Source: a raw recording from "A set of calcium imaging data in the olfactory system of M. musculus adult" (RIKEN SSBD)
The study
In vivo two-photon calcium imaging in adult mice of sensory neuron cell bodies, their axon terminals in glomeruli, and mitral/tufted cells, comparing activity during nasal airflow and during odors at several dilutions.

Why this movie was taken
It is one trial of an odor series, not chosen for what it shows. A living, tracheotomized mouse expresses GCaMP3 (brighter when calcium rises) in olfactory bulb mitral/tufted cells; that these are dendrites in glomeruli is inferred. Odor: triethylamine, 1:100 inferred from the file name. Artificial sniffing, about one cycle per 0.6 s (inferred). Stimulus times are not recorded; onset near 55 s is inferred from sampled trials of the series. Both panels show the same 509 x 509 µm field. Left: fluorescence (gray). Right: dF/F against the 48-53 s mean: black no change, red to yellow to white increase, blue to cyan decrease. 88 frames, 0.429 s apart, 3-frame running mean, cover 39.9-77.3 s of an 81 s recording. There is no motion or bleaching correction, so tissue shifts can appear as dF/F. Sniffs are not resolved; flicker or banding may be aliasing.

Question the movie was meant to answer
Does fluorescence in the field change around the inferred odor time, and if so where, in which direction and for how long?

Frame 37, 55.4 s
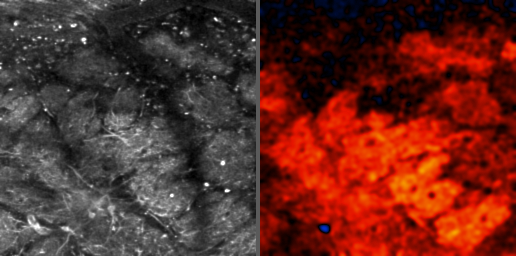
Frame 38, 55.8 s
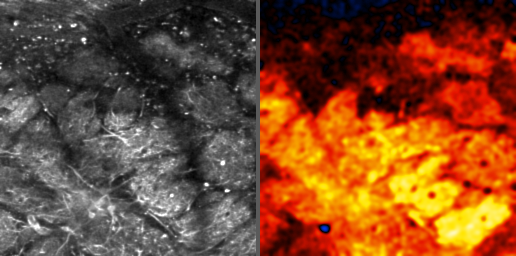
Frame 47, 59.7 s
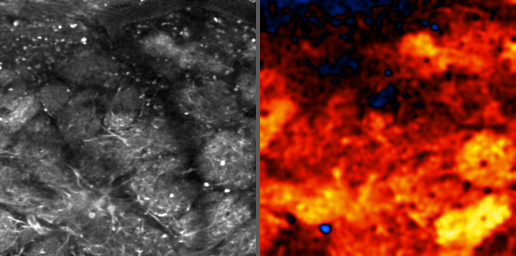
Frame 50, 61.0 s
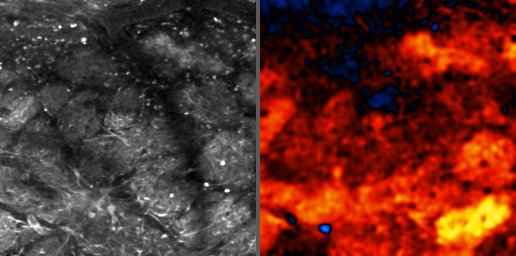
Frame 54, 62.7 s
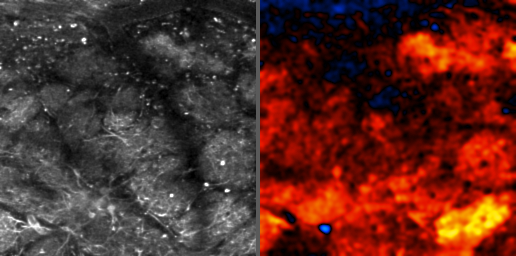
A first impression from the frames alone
Two distant glomeruli share a delayed onset, a late peak and an off-rebound. Seen: at 55.4 s the round glomerulus is only weakly and patchily raised beside strong responders. Both glomeruli then brighten strongly by 55.8-56.7 s, outlast the main cluster, and rise together again at 67.4 s as sustained tufts fall. Pairing of late onset with an off-response in two glomeruli on opposite sides of the field suggests a common input property rather than a local neighbourhood effect. Inference: feedforward inhibition may delay the onset and its release may produce the rebound, or both may receive input from receptors with similar slow kinetics.

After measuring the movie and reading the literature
Slow-rising glomerulus brightens again after odor ends
In three repeats in one mouse, one round patch of nerve-cell branches in the brain's smell center built up more slowly than its neighbours when an odor apparently began and brightened again when it apparently ended, while two distant patches shared the second brightening in only two repeats each.

The tests that would establish a cause could not be run: no sensory terminals, dilutions, blanks or stimulus times are available. The one test of the proposed link that could be run went mostly against it.

What is seen is narrower than first claimed. When triethylamine apparently arrives near 55 s, the round glomerulus reaches half its peak 0.37, 0.17 and 0.37 s after central glomeruli on the same scan rows in the three trials. With the 3-frame averaging undone, it reaches about half of its coming level in the first responding scan, when the centre is already near or above its own. The left oval and lower-left band also rise slowly. Row-matched patches start in the same scan, so this is a slower build-up or a delay below one frame. The round glomerulus peaks later than the centre in only 2 of 3 trials, and it does not outlast every neighbour.

About 12 s later it brightens again in 3 of 3 trials, by 31, 18 and 11 points where the largest chance excursion was 6. The left oval does so in 2 of 3 and the lower-left band in 2 of 3. Together that is 7 of 9 patch-trials, against 1 of 30 for the ten other responding regions. The regions were chosen after seeing the movie, in one field of one animal.

Averaging and the raster scan distort onset times and explain the early bottom rows, but they cannot make the off-rise, which is opposite in sign to the surroundings. In-plane movement is small; axial movement was not measured.

Does slow onset predict the off-rise? Across 13 regions rho is 0.47, 0.65 and 0.60, but without the three patches -0.15, 0.31 and 0.12. The upper-right tufts rise late without an off-rise, and two patches scarcely excited by odor do brighten at its end, in 3 of 3 and 2 of 3 trials. A shared input property is therefore untested.

Release from inhibition is my best guess for the off-rise, at 0.45. The slow rise may just as well come from input, since glutamate drive already varies in latency and rise time (PMC8059884). A falling concentration or an airflow step (PMC6768483) stays open.

The nearest known paper that I opened, PMC8474650, counts on-and-off responses in 28 of 500 M/T glomerular measurements. What is left as new is one repeatable glomerulus combining slow rise and off-rise. The source paper was not found.

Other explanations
1. Sensory input with slow receptor or mucosal kinetics. For: PMC8059884 reports glomerulus-specific latencies, rise times and facilitating glutamate drive to M/T dendrites, with OSN latencies overlapping. Against: nothing measured here; terminals not on offer. 0.6 for the slow rise. For the off-rise, recovery from saturation or block of receptor neurons as a high concentration falls: 0.25. Against: complex off types were not seen in the input measurements of PMC8474650. A dilution series is the missing test.

2. Airflow or pressure step at valve switching. For: PMC6768483 found post-odor activation of ventral lateral-bulb OSN glomeruli by vacuum onset in clean air; this dataset itself concerns airflow. Against: the dorsal bulb lacked it there, and artificial sniffing should fix nasal flow (inferred). 0.15; a blank trial is the missing test.

3. Raster scan plus 3-frame averaging. It does create the early bottom-row rise and blurs all latencies. Against: row-matched columns still differ in 3 of 3 trials. It cannot cause the off-rise, which opposes its neighbours. 0.03 as the whole story.

4. Motion, focus or neuropil bleed. Against: small in-plane shifts, opposite signs across one border, three repeats. Axial motion was not measured. 0.03.

5. Shared input class of the distant patches. RG-LE r 0.981, RG-LB 0.977, but the common on-transient dominates and LE and LB drop out of the off-rise in different trials. 0.12, untested.

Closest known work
Nearest: PMC8474650 (opened as passages). M/T glomerular output in mouse: 438/500 measurements fast on-type, 28/500 on-and-off, 18/500 slow rise to the first odor with suppression on repeats, 2/500 off only; complex types not seen in input. Same: M/T glomeruli with both on and off responses. Left as new here: only that one glomerulus in this field combines a slow rise with an off-rise in 3 of 3 trials, for triethylamine; the passages read do not state that pairing, but the paper was not read whole and its traces were not seen.

PMC13066794 (opened as passages): distinct, anticorrelated on and off ensembles in mouse M/T glomerular dendrites; release of inhibition proposed. RG differs by being strong in both.

PMC8059884 (opened as passages): diverse latency, rise and facilitation in glutamate drive; explains a slow rise without inhibition.

PMC6768483 (opened as passages): airflow-driven post-odor responses in lateral-bulb OSN glomeruli.

PMC4219419 (opened as passages): occasional mitral off-responses, none in almost 1000 external tufted cell-odor pairs.

PMC3578271 (opened as passages): off-responses in 2% of 91 responding glomerular regions.

PMC11908152 (opened as passages): non-monotonic concentration responses; offset terms not found.

PMC3610170 (opened as passages): apparent offset responses from sniff bursts in awake mice.

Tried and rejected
First script failed on a missing module. Raster delay as the whole cause: rejected by row-matched columns. Whole-frame latency: rejected for row-matched regions. Drift: rejected by in-plane registration; axial shift not measured. Chance fluctuation as the RG off-rise: rejected against baseline and plateau windows. A field-wide law linking slow rise to off change: over 678 blocks rho 0.32, 0.43, 0.24, without the three patches -0.10, 0.33, -0.12; k-means regions 0.22-0.41; hand regions in a check give the same verdict. The negative link of sustained level to off change (-0.47 to -0.73) is near-trivial because sustained regions fall. An earlier draft said that all regions start in one scan; wrong for the bottom rows, corrected. Long deconvolution to the offset avoided because errors accumulate.

